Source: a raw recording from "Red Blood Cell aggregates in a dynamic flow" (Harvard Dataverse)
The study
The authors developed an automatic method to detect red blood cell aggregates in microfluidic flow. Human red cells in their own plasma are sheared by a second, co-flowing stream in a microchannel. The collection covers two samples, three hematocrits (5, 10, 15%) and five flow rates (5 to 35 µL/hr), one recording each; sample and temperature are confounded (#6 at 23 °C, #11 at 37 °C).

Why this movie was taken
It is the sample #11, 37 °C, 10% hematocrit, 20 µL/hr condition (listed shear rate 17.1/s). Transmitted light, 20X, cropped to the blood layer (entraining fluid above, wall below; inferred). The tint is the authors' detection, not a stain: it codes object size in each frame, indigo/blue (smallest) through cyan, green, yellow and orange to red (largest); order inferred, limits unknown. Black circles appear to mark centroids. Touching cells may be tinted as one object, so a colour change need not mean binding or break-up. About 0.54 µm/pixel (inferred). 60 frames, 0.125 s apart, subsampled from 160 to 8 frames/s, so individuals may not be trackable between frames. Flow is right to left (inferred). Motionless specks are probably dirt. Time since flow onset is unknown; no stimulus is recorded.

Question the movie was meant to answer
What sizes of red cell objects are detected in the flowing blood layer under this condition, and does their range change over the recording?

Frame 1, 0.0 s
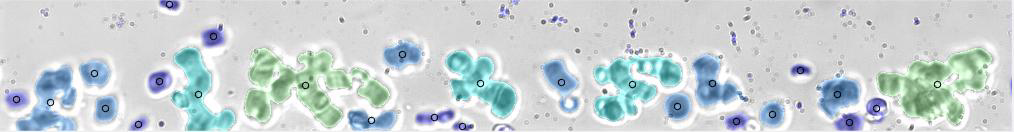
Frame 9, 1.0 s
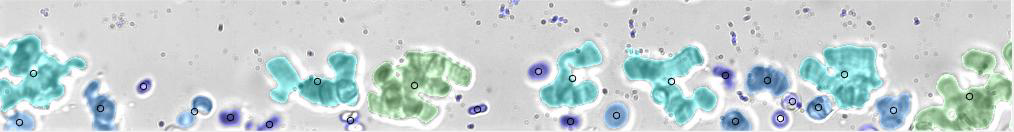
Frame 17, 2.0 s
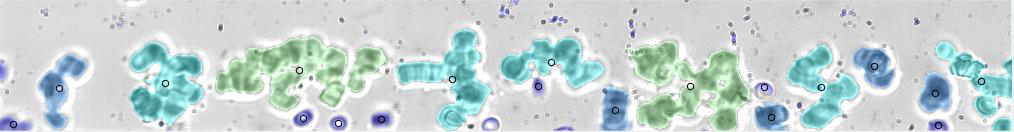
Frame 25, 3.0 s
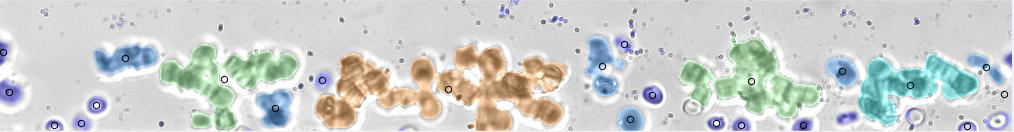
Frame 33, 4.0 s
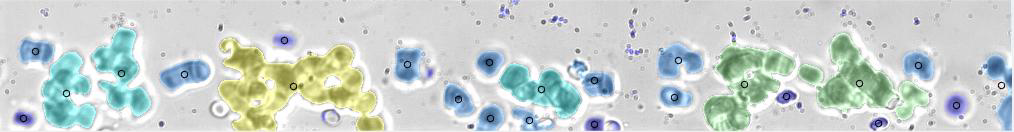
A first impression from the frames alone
Shear inside the cell layer may be much weaker than the listed 17/s. Seen and tracked in the notes: average speed rises only from about 0.1 mm/s near the wall to about 0.3 mm/s higher in the layer. Inference: over a layer roughly 50 µm high at the inferred scale, this is an in-plane gradient of about 4/s, several times below the listed value. Established: in a two-stream study at this hematocrit, aggregates were largest below about 10/s (PMC6053157). A weakly sheared, partly plug-like layer could explain why networks over 200 µm survive in a nominally 17/s recording. The shear might be concentrated at the upper interface or across the channel depth, and the probable tumbling cell could indicate a higher local value. Scale, crop boundaries, depth averaging and frame-to-frame matching are all uncertain.

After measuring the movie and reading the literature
Tracked red cells show weaker shear than listed
None of 24 single cells or small clumps followed above the wall moved as fast as the listed shear rate would require, but close to the wall the measurement is too coarse to rule that rate out, and the same kind of shortfall in three other recordings points to a difference in how shear was measured more than to a special flow.

Blood entrained by a faster saline stream should slide in layers, slow at the wall and faster towards the saline. Two tests that would settle the cause could not be made: cell depth is not recorded, and neither the full-rate film nor the tracer profile was available. A third, asking whether small objects at the same height are slower than aggregates, came out null in this movie.

What is seen: objects move 24-35 pixels per frame in the lowest rows and about 70 in mid-layer, a gradient of 4.1/s (3.4-4.7) across the layer. It is uneven: 6.4-8.4/s in the lowest rows, nearly flat above. None of 24 small tracked objects above the wall band reached, or came within 25% of, the speed a uniform 17.1/s requires. When I moved and rotated the movie's own aggregates in a computed 17.1/s shear, the layer top travelled 142-206 pixels, not 70. So uniform 17/s motion of the visible objects is excluded at the listed interval. Near the wall it is not: there the control cannot separate 8 from 12 or 17/s.

The reading that the fluid itself is weakly sheared is only partly supported. The listed rate is probably the slope of tracer velocity at mid-plane. The film projects cells from a 60 µm depth, with aggregates that turn as semi-rigid bodies; projection and averaging alone could therefore produce part or all of the shortfall. Sampling one frame in twenty limits tracking, and the crop may exclude the wall. Fixed wall-side bands fall short 1.9-2.8 times in this movie and three others; one more was unmeasurable. Wider bands give 3.2-5.4 times, and whole layers 3.8-15, so there is no single factor. In the two 7.5 µL/hr movies aggregates do outrun small objects in the same frames (21 of 29 and 23 of 26 in the top band), consistent with off-mid-plane cells; in the movie under study they do not (11 of 19), which fits a raft about as well.

I favour a measurement mismatch at about 50%, with a real raft-like upper layer at about 30%. Plug-like flow of aggregating cells and depth-averaged underestimates are both documented (PMC4065105). The nearest paper, PMC6053157, by its caption plots tracer profiles at this flow rate and hematocrit, but the figure could not be seen. What is left as new is the comparison itself. The survival of networks over 200 µm cannot be attributed to weak shear from this movie.

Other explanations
(1) Genuinely weak, partly plug-like shear in the upper part of the layer, with a steeper wall zone (about 30%). For: flat profile above row 70; steep near the wall; the main movie's small and large objects move alike (paired test null), as in a raft; aggregating blood can be plug-like (PMC4065105). Against: a shortfall in all measurable movies; the authors describe linear blood-layer profiles; the wall-band slope may be 8-17/s given the control, so a listed slope fitted near the wall could still be right.
(2) Time base or metadata error (about 12%): a true interval near 0.05 s would raise every gradient 2-3x. For: fixed-band ratios of 1.9-2.8. Against: ratios differ between movies (3.2-5.4 over 72 rows); paper gives 1200 frames in 7 s at 160/s. A rough check from µPIV settings (6-10 px in up to 15 ms at 0.27 µm/px, 0.1-0.2 mm/s) fits 15H_Q5 (0.11 mm/s) but the same arithmetic puts the fastest flow at about 0.8-1.35 mm/s, above the roughly 0.6-0.7 mm/s seen in 15H_Q35; so it is mixed evidence. Not testable from this file.
(3) Listed rate measured at another moment with another camera (about 8%): 10H_Q7.5 slows from about 52 to 32 px/frame within its recording. The main movie changes from about 68 to 82 px mid-layer, 40-41 at the wall.
(4) Matching failure: lowers slopes by about 25% up to 8/s and saturates above. It cannot produce the 70 px layer top, but it does limit the wall-band slope.

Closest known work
Nearest opened: PMC6053157 - apparently the same device and protocol, including sample #11 at 10% H and 20 µL/hr; reports shear from tracer µPIV slope at mid-plane and larger aggregates below 10/s. Differs: tracers, not cells, and the profile is taken as linear. PMC4065105 (opened, passages): human red cells in a 50 µm channel; aggregation makes flow plug-like, depth averaging lowers measured speed (about 0.66). Differs: single stream, Dextran, no listed rate to compare. PMC3758353: search result only, not opened. Left as new: only the comparison of object motion in these movies with their listed rates.

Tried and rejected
Depth from brightness or texture: no consistent relation. Small-versus-large difference in the main movie: significant when windows are pooled, null when paired by frame, dropped. One linear profile through the layer: rejected. Hand-chosen steep bands: replaced by a fixed band. Zero-lag peaks in dense movies: static specks or tint gaps. 15H_Q35: too few matches. Upper-envelope (90th percentile) slope as a mid-plane proxy: 3.3/s overall, 5.7/s (1.8-8.9) near the wall.

